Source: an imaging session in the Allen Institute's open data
# Running recruits inhibitory cells throughout the upper layers of visual cortex, on different terms for different cells

When this mouse moved, almost every inhibitory neuron recorded in its primary visual cortex became more active. A slow walk did nearly as much as a sprint. At first sight the inhibitory network had a single switch.

Two things suggested that it had more. During a few passages of a film, one group of cells lost two thirds of its running-related activity although the mouse ran on at the same speed, while a second group, mixed in among the first, lost almost none. And after most runs, cells near the surface dropped back promptly, while deep cells stayed partly raised for one to two minutes. The activity of these cells depended on whether the animal was moving, on what it saw while moving, and probably on how recently it had run.

## The circuit and the experiment

Inhibitory neurons are a minority of cortical cells, and other work has divided them into families with different targets. Parvalbumin (PV) cells inhibit the cell bodies of excitatory neurons. Somatostatin (SST) cells inhibit their dendrites. Cells containing vasoactive intestinal peptide (VIP) mainly inhibit SST cells, and so can release excitatory neurons from inhibition. Layer 1, just under the surface, has its own inhibitory cells, which sit among the long-range inputs arriving there. These families respond differently to vision and to arousal, so a change of state can alter where inhibition lands as well as how much there is.

Here the calcium indicator jGCaMP8s was targeted to inhibitory neurons of all families in one male mouse, nearly eight months old. The session supplied 697 usable cells at seven depths from 44 to 345 µm, in a column 400 µm wide running from layer 1 to about the top of layer 4. Each was sampled 9.5 times a second. Their families are unknown, and every family name attached to them below is a guess.

The head-fixed mouse stood on a running disc and watched films for 76 minutes, with no task. Fifty-five films were shown once each. In the middle of the session one 81-second film was shown 20 times in a row. The films themselves were not available, nor was any measurement of the pupil or of eye movements.

The mouse ran through most of the first ten minutes, while fluorescence was still settling, so the numbers below describe the remaining 65 minutes. In that time it was still (under 0.5 cm/s) for 47% of the time, shuffled for 28% and ran (over 5 cm/s) for 25%. Activity, averaged over half-seconds, is given in units of each cell's own standard deviation (SD). The "running effect" is activity during running minus activity during stillness.

The cells were clearly visual. The population responded within 0.2 s of a change of film, and 98% of cells followed the repeated film more consistently than time-shifted copies of their activity did. On held-out showings, movement predicted 15% of a typical cell's variance, and adding the film raised this to 28%.

## 1. Running recruits almost every inhibitory cell

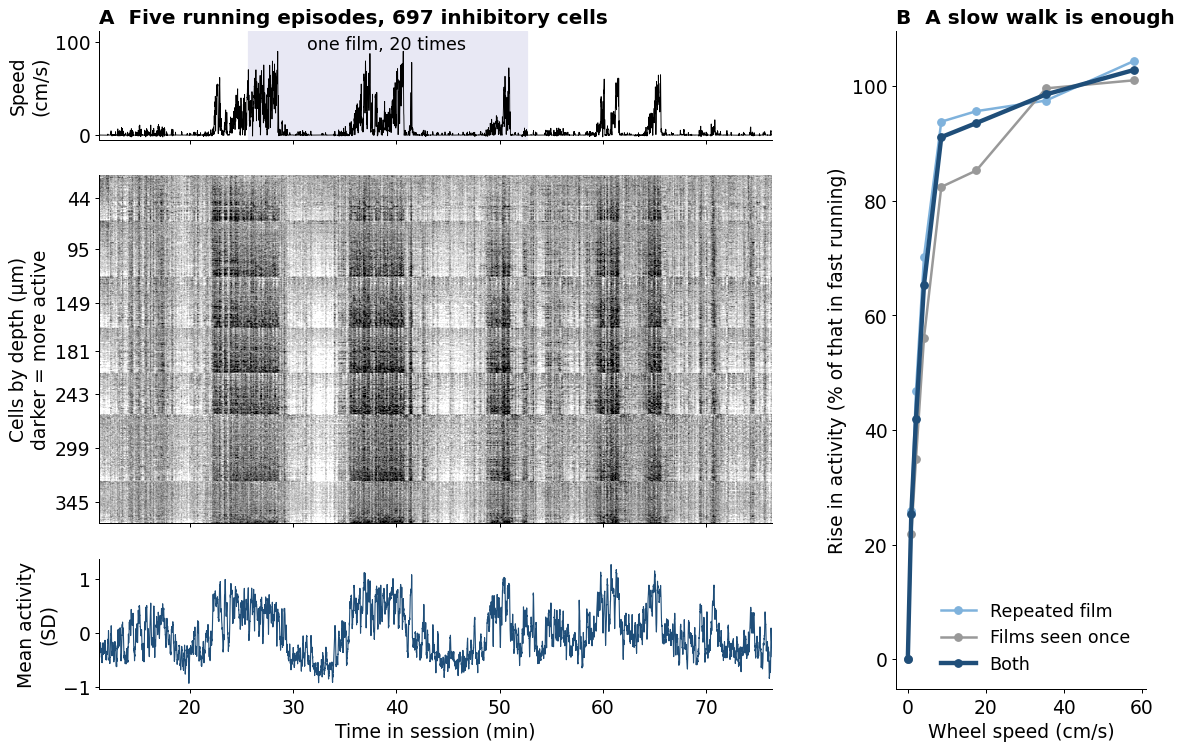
The five running episodes appear as dark bands through all seven depths (panel A). Of the 697 cells, 690 were more active during running. The rise exceeded chance in 96% of cells, and just one cell was significantly suppressed. The median effect was 0.8 SD, largest at 181 to 243 µm (1.1 SD). In the 310 cell bodies that stood out most clearly from their surroundings, that excess brightness grew by a median of 34%. It grew by about 40% down to 243 µm, but by only 15% deeper.

Such unanimity could be an artefact. But 99% of cells still rose when the same moments of film were compared. When the glow of the surrounding axons and dendrites, the neuropil, was subtracted in full, which was possible at every depth but 44 µm, 93% still rose and only 3% fell significantly. Changes in blood vessels also alter fluorescence, but their average effect at running onset in this area was about 1% in another study (Yogesh and colleagues, eLife 2025).

The result agrees with reports that VIP, SST and PV cells all increase their activity with locomotion during visual stimulation (Pakan and colleagues, eLife 2016). It differs from what is seen in front of a blank screen, where several inhibitory types, including putative PV basket cells, are most active at rest (Bugeon and colleagues, Nature 2022). Cells that preferred rest were rare here. Probably the continuous film explains this: running strengthens the visual drive to excitatory cells, and they carry their inhibitory partners up with them. Very quiet cells may also have escaped detection.

## 2. A slow walk is enough

This mouse tended to begin a run by rocking the disc, gather speed gradually and then stop abruptly. Its inhibitory cells reached their ceiling long before it reached full speed (panel B above). Taking the rise during fast running, over 24 cm/s, as 100%, shuffling at 1.5 to 3 cm/s already gave 42%. Walking at 6 to 12 cm/s gave 91%, and sprinting above 48 cm/s gave 103%. The early ceiling appeared in both the repeated film and the films seen once. Among 606 cells with a sizeable running effect, fewer than 3% needed more than a walk to reach half of it.

Even a fidget counted. At 107 small movements that broke a spell of stillness, the population jumped by 35% of the full running effect within half a second.

These cells therefore say much about whether the animal is active and little about how fast it is going. Acetylcholine is a plausible cause, because the axons that deliver it to visual cortex carry a nearly binary locomotion signal (Yogesh and Keller, eLife 2024). Saturation of the indicator could add to the ceiling, although the cells still rose and fell strongly with the film during running.

## 3. Three groups of cells share the same tissue

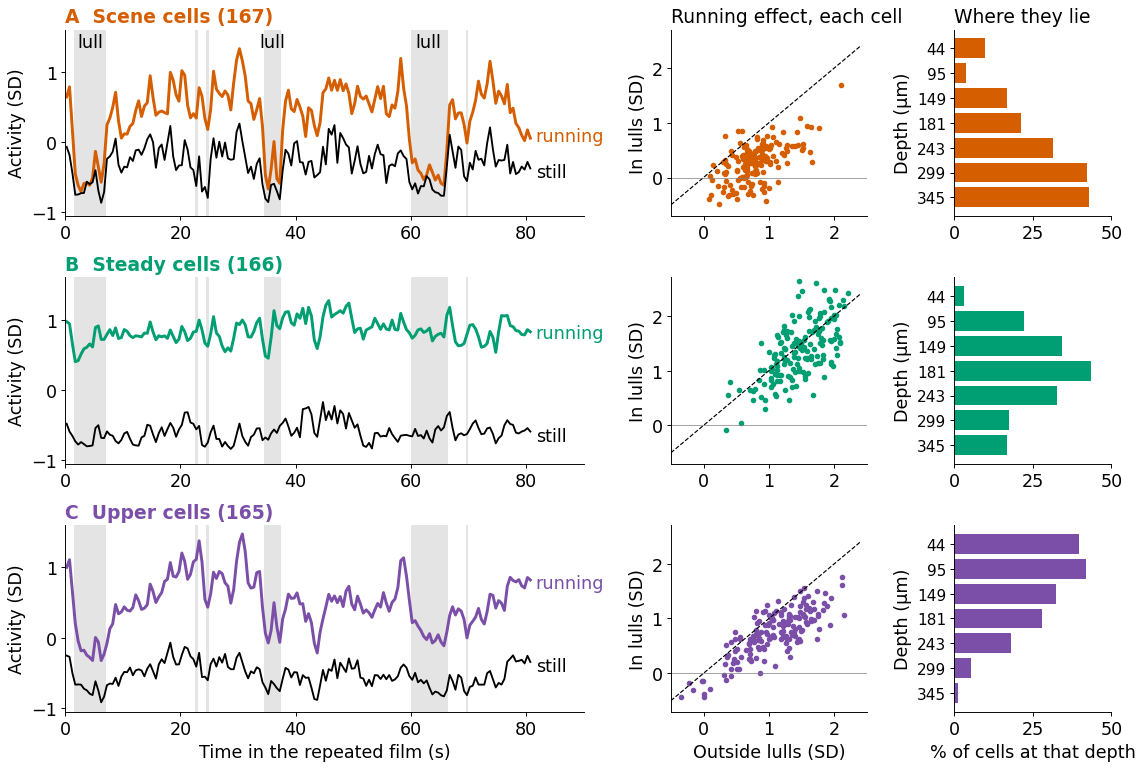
Beneath the common rise, some cells fluctuated together more than others. When they were sorted into five groups on this basis, three were prominent, each holding about a quarter of the population. The names here are only descriptive.

The 167 "scene cells" followed the film most closely. They became commoner with depth and made up over 40% of cells at 299 and 345 µm. The 166 "steady cells" had the largest running effect and held a plateau for as long as the mouse kept moving. They peaked at 181 µm, where they were 43% of cells, and were almost absent at 44 µm. The 165 "upper cells" combined a large running effect with slow swells of visual activity. They made up about 40% of cells at 44 and 95 µm and only 1% at 345 µm. The remainder were 102 faint, mostly superficial cells and 97 mostly deep cells with intermediate behaviour.

The groups were identified from the films seen once. During the repeated film, 88% of the cells in the three groups again resembled their own group more than the other two. The borders were soft, however, and a fresh sorting moved many cells across them. The groups are better seen as poles of a continuum than as sharp classes.

Within a depth they were thoroughly mixed. A cell's nearest neighbour belonged to its own group 28% of the time, against 30% by chance. This suggests that membership reflects a cell's inputs and receptors, as cell types would, and that patches of tissue are not simply brightening together.

## 4. Some film passages cancel most of the running effect in scene cells

The repeated film contained three passages, 3 to 6.5 seconds long, in which the scene cells fell quiet. Together with a few brief dips, these lulls make up the fifth of the film shaded grey in the figure above. In them, a scene cell in a running mouse looked much like a scene cell in a resting one.

On showings not used to locate the lulls, the scene cells' running effect shrank from 0.78 SD to 0.28 SD. They kept 35% of it (95% interval 25 to 45%). The steady cells kept 95% (90 to 102%), going from 1.45 to 1.37 SD. The upper cells lay between, at 69%. During running, 455 cells in the whole population were significantly less active in the lulls and 35 were more active. Of those 35, 25 were steady cells.

The mouse did not slow down: its median running speed was 27 cm/s in the lulls and 26 cm/s outside them. The contrast appeared in each of the three running episodes that overlapped this film. It also belonged to the cell bodies. The neuropil around scene cells and around steady cells behaved alike, keeping 55% and 57%, and subtracting it in full widened the gap between the groups to 21% against 100%.

The cancellation had limits. Scene cells at 299 and 345 µm kept a little over half of their running effect, while those at 149 to 243 µm kept about an eighth. And not every quiet moment worked. When quiet moments were instead taken from the resting neuropil, which picks out many brief dips, scene cells kept 78% and steady cells 94%. Only the sustained lulls removed most of the effect.

The probable explanation is that running reaches these groups by different routes. Scene cells behave as though running amplifies a visual input, or supplies a drive too weak to make them fire without one. Steady cells behave as though running alone is enough. Other work offers a parallel: in darkness most VIP and PV cells still respond to locomotion, while SST cells largely do not (Pakan and colleagues). VIP cells also prefer weak contrast, whereas SST cells prefer strong contrast (Millman and colleagues, eLife 2020).

My guess is that the lulls are dim, low-contrast or static shots, that the steady group is rich in VIP cells, and that the scene group holds SST cells and some PV cells. The upper group probably includes the inhibitory cells of layer 1. If so, a running mouse that meets a weak scene keeps its disinhibitory cells active while much of its other inhibition falls away, which could help it to see faint things.

## 5. Deep cells stay partly raised after the mouse has stopped

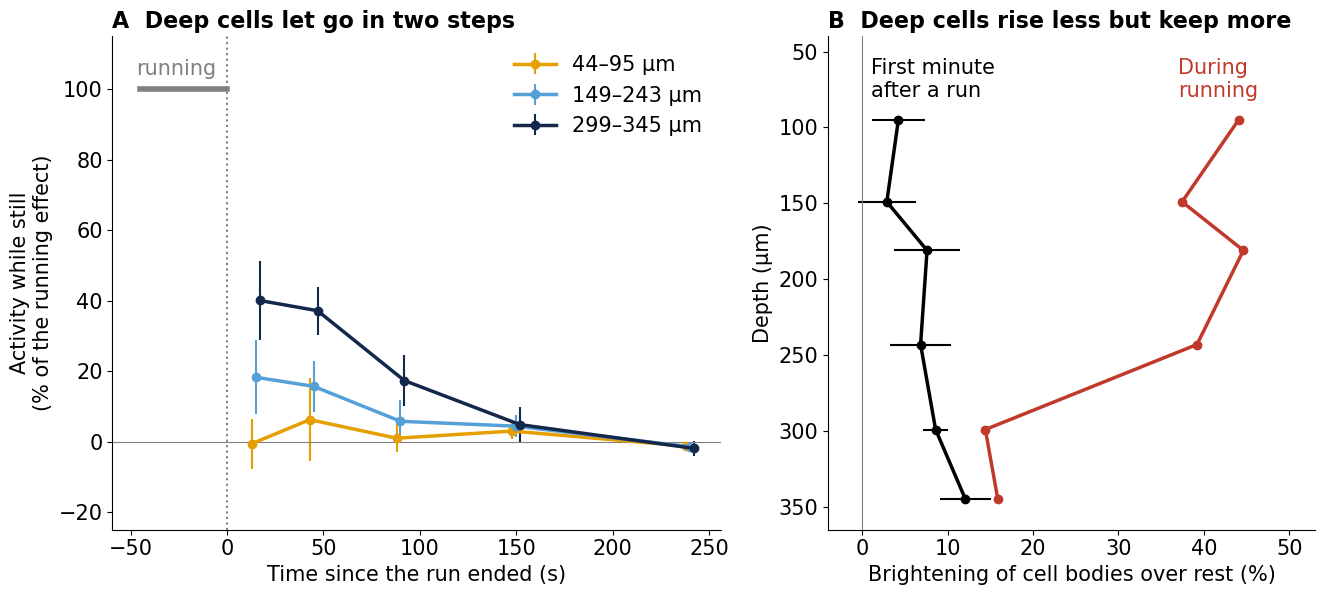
The end of a run did not reach all depths at once. After a stop, the figure counts only moments when the disc was still, and compares them with rest two to five minutes later. Error bars show the standard error across five stops.

In the first minute, cells at 44 to 95 µm retained just 3% of their running effect (panel A). Cells at 149 to 243 µm retained 16%, and cells at 299 to 345 µm retained 38%. The remainder was positive in 94% of deep cells and a larger share in deep than in superficial cells after all five stops. In the second minute the deep cells still held 18%.

Part of this gradient arises because deep cells rose less in the first place. Panel B shows the brightness of the clearest cell bodies with the neuropil subtracted in full, which shrinks the deep running effect and leaves a larger share of it standing after a stop. The lingering brightness was 3 to 4% at 95 and 149 µm, 7 to 8% at 181 and 243 µm, and 9 to 12% in deep cells. A modest slow signal thus reached the middle depths too, where a much larger fast one dwarfed it.

A slow indicator cannot explain it, since the same deep cells dropped within a second at the start of a lull. Comparing identical moments of film left the difference intact, at 48% in deep cells against 9% in superficial ones. Cells at the edge of the image suggest that the brain sat slightly displaced for up to a minute after a stop, but the deep signal outlasted that displacement after four of the five stops.

This is nonetheless the least secure finding. It rests on five stops. A sixth, at the end of the opening run when fluorescence was still settling, showed the opposite pattern. Slow changes in blood volume, which can affect different depths differently, could contribute.

If the signal is neural, it probably reflects arousal that outlasts movement. After locomotion, noradrenaline axons in cortex fall quiet quickly, while acetylcholine axons decline slowly along with the pupil (Reimer and colleagues, Nature Communications 2016). One guess is that superficial cells follow a fast signal tied to movement, while deep cells inherit a slower change in the input from the thalamus.

## 6. State changes a cell's film response more than time does

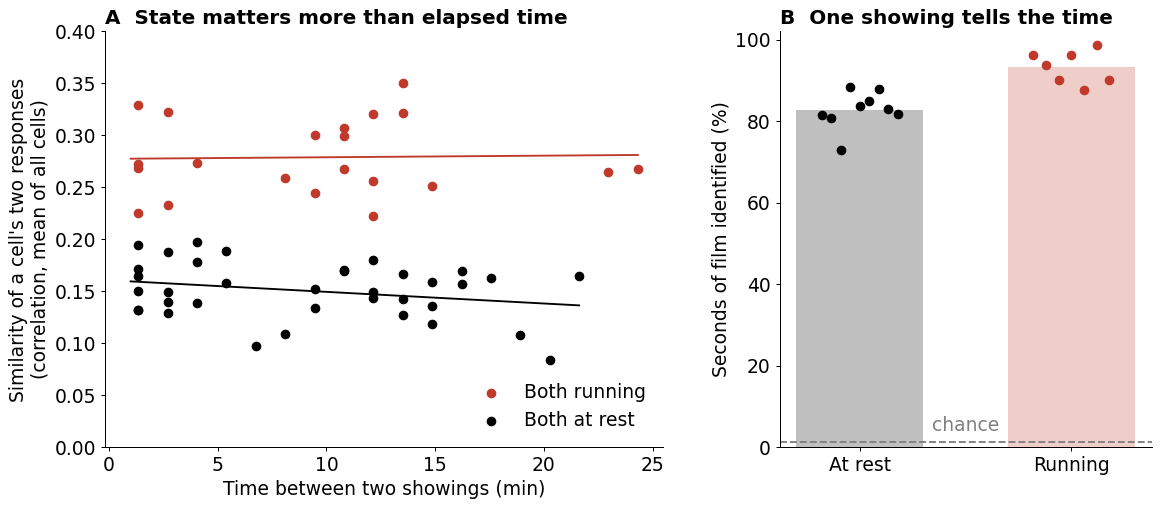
Running enlarged the repeatable rises and falls that the film evoked by a factor of 1.75 (95% interval 1.6 to 1.9), and 96% of cells showed some enlargement. The factor was 1.6 in scene cells, 2.0 in upper cells and 2.1 in steady cells. So the steady cells did more than add a constant. Each had its own film response riding on the plateau, and these responses partly cancelled in the group average.

Larger responses were more dependable. A cell's activity on two single showings correlated at 0.28 on average when the mouse mostly ran through both, and at 0.15 when it mostly rested (panel A). The time between showings hardly mattered. During running, showings a few minutes apart and showings 12 or more minutes apart both agreed at 0.28.

With trial-to-trial noise discounted, responses recorded 17 to 18 minutes apart in the same state correlated at 0.91, in running and at rest alike. Responses in different states correlated at only 0.78 (0.73 to 0.82). Each cell thus kept its preferred moments over the repeated block, and running partly re-weighted them. Altered input from the thalamus could do this. So could a wider pupil or a shifted gaze, which this session cannot separate from changes in the brain.

The population also carried a detailed record of the film. From one showing, its activity identified the correct second out of 81 in 93% of cases during running and 83% at rest, where chance is about 1% (panel B). The dominant shared time course accounted for only 35% of the repeatable visual signal, and ten patterns were needed to reach 81%. Inhibitory cells pool input from many excitatory neighbours, but these cells probably did not all pool the same ones.

## 7. Shared fluctuations follow the groups

Pairs of cells correlated at 0.24 on average during the repeated film. Most of that came from the film and from slow changes of state. With those removed, the correlation was 0.06 at rest and 0.05 during running. Imaging noise lowers these values and shared neuropil raises them: subtracting it in full roughly halved them.

What remained respected the groups, with or without the neuropil. At rest, cells of the same group at different depths correlated at 0.09, against 0.05 for cells of different groups at different depths and 0.07 for cells of different groups at the same depth. Distance mattered only modestly: correlations at rest fell from 0.085 for close neighbours to 0.07 for cells over 300 µm apart.

The steady cells correlated at 0.12 in resting showings and 0.05 during running, but much of that difference came from fidgets, which filled a fifth of the resting time. Away from any movement they correlated at only 0.05 to 0.08, about as much as scene cells. They probably share a movement signal that flickers with each fidget and sits near its ceiling during a run. The upper cells went the other way, from 0.07 at rest to 0.10 during running.

## What this session adds

In this one mouse, movement raised the activity of nearly all recorded inhibitory cells, and the rise had separable parts. One part, strongest in the middle of layer 2/3, persisted through the film's lulls. Another, in cells mixed among the first, depended on the scene and vanished most completely at those same depths. A slower part, clearest in deep cells, seemed to outlast the run by a minute or two. Some inhibitory cells mainly inhibit other inhibitory cells and no excitatory cells were recorded, so the net effect on cortical output remains unknown. The clearest prediction is about identity: if these same cells are later typed by their gene expression, those that stayed active through the lulls should be disproportionately VIP cells.

